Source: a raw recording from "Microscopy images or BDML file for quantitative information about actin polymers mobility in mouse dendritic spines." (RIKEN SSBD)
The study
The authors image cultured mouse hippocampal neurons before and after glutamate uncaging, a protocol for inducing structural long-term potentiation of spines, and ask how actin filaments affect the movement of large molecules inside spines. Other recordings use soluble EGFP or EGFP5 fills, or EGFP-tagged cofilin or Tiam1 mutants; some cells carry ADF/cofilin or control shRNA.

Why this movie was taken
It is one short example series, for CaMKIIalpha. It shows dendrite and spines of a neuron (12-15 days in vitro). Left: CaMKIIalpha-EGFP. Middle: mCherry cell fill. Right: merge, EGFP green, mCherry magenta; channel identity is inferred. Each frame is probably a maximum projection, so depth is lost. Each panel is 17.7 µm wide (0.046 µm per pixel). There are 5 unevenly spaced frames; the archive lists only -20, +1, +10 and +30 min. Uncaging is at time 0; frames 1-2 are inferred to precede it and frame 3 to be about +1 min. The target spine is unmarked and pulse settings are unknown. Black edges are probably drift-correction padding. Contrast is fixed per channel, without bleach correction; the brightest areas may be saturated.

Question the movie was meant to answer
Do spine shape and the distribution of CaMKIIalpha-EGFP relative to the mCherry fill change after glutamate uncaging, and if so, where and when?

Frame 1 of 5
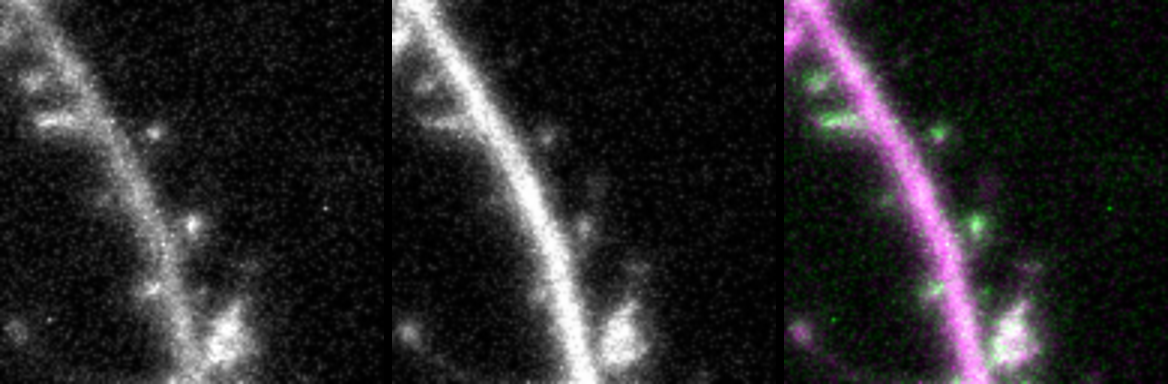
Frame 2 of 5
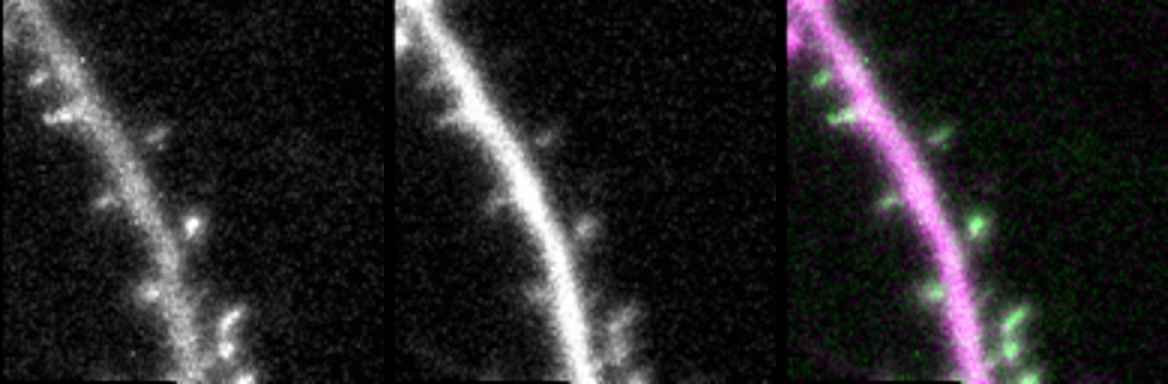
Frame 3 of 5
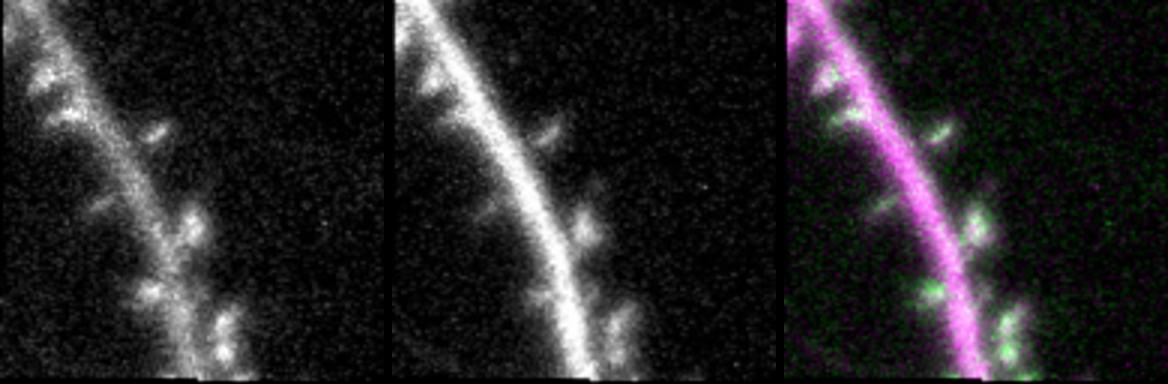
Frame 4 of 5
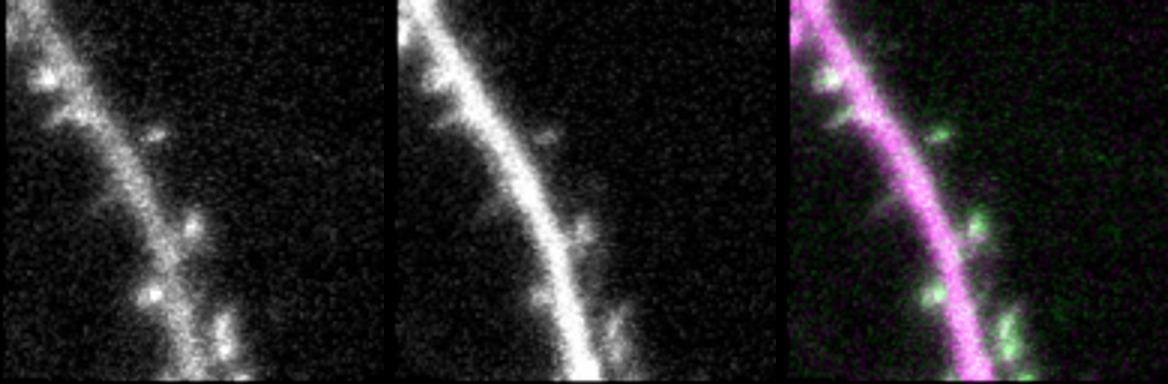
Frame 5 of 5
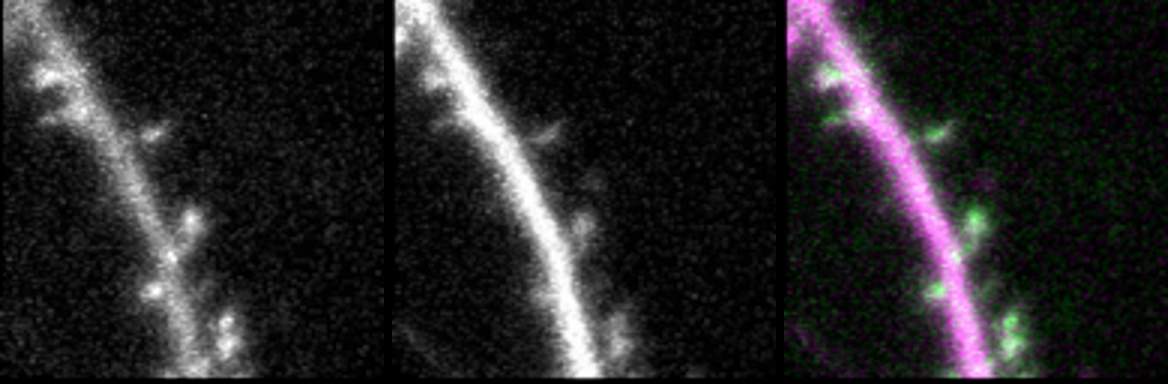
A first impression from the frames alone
One spine stays enlarged while its CaMKIIα remains diluted relative to volume. The uppermost head gains about threefold mCherry in frame 3 and still has about twice its baseline fill in frame 5, while its CaMKIIα settles only about a third to 1.4-fold above baseline. In the merge it changes from kinase-dominated to nearly balanced and stays so. A sustained enlargement is the known course of structural potentiation. The lasting fall in kinase-to-fill ratio suggests that binding sites (actin, postsynaptic density) do not scale with the new volume within the movie. Alternatives are tilt, overlap with the shaft (the head moves closer to it) or the wrong target.

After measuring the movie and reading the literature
Spine stays bigger; lasting kinase dilution not established
In one movie, one of seven measured nerve-cell spines stayed two to three times brighter in a filler dye, but the kinase inside it also roughly doubled, and its later shortfall relative to the dye is no larger than the measurement spread and also appears in two spines that did not keep growing.

What decides the claim is missing: no z-stack, no marked target, no measure of bound kinase or synaptic scaffold, and only one CaMKII movie. Cause and mechanism are therefore untested.

The first reader saw the uppermost spine stay enlarged while CaMKIIα remained diluted, and inferred that binding sites fail to keep up with volume.

The enlargement is seen in 1 of 7 heads. After shaft haze is subtracted, its fill rises about fourfold in frame 3 and stays near 2.7-3 times baseline in frames 4-5; 144 choices of region and haze agree. Shaft colour shows no trend, so bleaching does not explain it.

The kinase was underestimated. Uncorrected, EGFP gains about 1.3-fold; corrected, it doubles, although the range is wide.

The ratio has an early and a late part. In frame 3 it falls to about half. This occurs in 3 of 7 heads, the three whose fill more than doubled; one other head instead gains kinase. The added signal in the three has a ratio of 0.60-0.67, near that of the shaft edge. I infer that new volume first fills with dendritic cytosol.

The late part is weak. The median is about 0.72 of baseline, but reasonable choices reach 1.03-1.10, and Gaussian integrals return to baseline in frame 5. Ratios wander spontaneously between the two baseline frames by 0.27 log units rms over 7 heads; the late shortfall is 0.32-0.33. A ratio below both baselines in frames 4 and 5 is found in 3 of 7 heads, but two of these did not stay enlarged. That count speaks against a shortfall caused by growth.

Several measurements oppose my caution. Box ratios in this head stay below both baselines, joint fits stay well below frame 2, and MID and UPR regain their ratio by frame 5. The display is a maximum projection. A constant-ratio head injected near the shaft loses fill and its measured ratio rises, so projection did not obviously create the fall and could hide part of it. Real tilt or neck overlap was not reproduced, and absolute ratios carry about 20-25% error. Omitting the gamma inversion does not change the counts.

The source paper was not found. The nearest paper opened already reports CaMKII content rising strongly with mCherry-measured enlargement after uncaging; an early peak followed by lasting enlargement is also known. What is left as new is one head's possible late shortfall, which this movie cannot establish. The scaling claim for binding sites is not supported.

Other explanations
1. Real residual dilution in this head in frames 4-5. For: median 0.72-0.73 of baseline; MID and UPR recover by frame 5; the maximum-projection injection bias runs the other way. Against: 5-95% ranges reach 1.03-1.10; Gaussian integral at baseline in frame 5; comparable to the spontaneous spread; LEFT2 and LEFT3 show it without lasting growth. About 30%. Even if real, 'binding sites do not scale' is untested, and the doubling of EGFP does not favour it.

2. Shaft overlap, tilt or depth change makes the whole effect. For: the head approaches the shaft by about 0.3-1 µm; in frame 4 the strip at d -34..-25 px is near baseline in mCherry and the gain is nearest the shaft. Against: a peak above haze in both channels; injected constant-ratio heads on the clean right side did not lose ratio on approach by more than 0.08 (additive), and gained ratio and lost fill under maximum projection. The injections do not reproduce tilt or a real neck. About 8%.

3. Bleaching or gain drift. Against: shaft-edge ratio 0.64-0.74 without trend. Under 3%.

4. Wrong target, or several spines stimulated: 3 of 7 heads grow in frame 3, so the target cannot be named. This bears on cause only.

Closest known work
Nearest opened: PMC4472229 (passages). Uncaging on spines expressing GFP-based Camui-CaMKIIα plus mCherry; the Fig. 1 caption says CaMKII content 'dramatically increased in stimulated spine' with mCherry enlargement. Same: kinase gain with growth. Differs: slice CA1; no long volume-normalised ratio in the passages read. Left as new: only the unproven residual shortfall in frames 4-5 of one head.

PMC5011767 (opened, passages), Noguchi/Kasai: the LTP protocol accumulates and confines cofilin in enlarged spines; it cites CaMKII recruitment. Differs: another protein.

PMC7854602 (opened, passages): photoactivatable CaMKII enlarges spines by about 220%, relaxing to 150% after 20-30 min. Same: early peak, then sustained enlargement. Differs: trigger; no kinase/fill ratio in the passages read. Its reference list names Zhang, Holbro and Oertner 2008 on input-specific αCaMKII accumulation (not opened).

PMC10484527 and PMC6592955: opened by word search only, nothing on this ratio found. PMC2719773 and PMC6673528 are not in the open collection.

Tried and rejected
Raw ROI sums: dominated by shaft haze. Mirror-side haze: unsuitable, since same-side haze is broader. Narrow ROI (d below -20 px): loses the head as it nears the shaft. First injection test, on the left side: poor flanks, unstable; replaced by one on the clean right side, where even additive recovery of a true 1.5 ranged 1.12-1.84 between frames and distances, so absolute ratios carry about 20-25% error. LEFT2 and LEFT3 lose fill or fluctuate and LOWR is obscured in frame 1 by a large bright structure, so they are weak comparators, but they are counted. First script failed on an import. Two searches were refused at the limit.

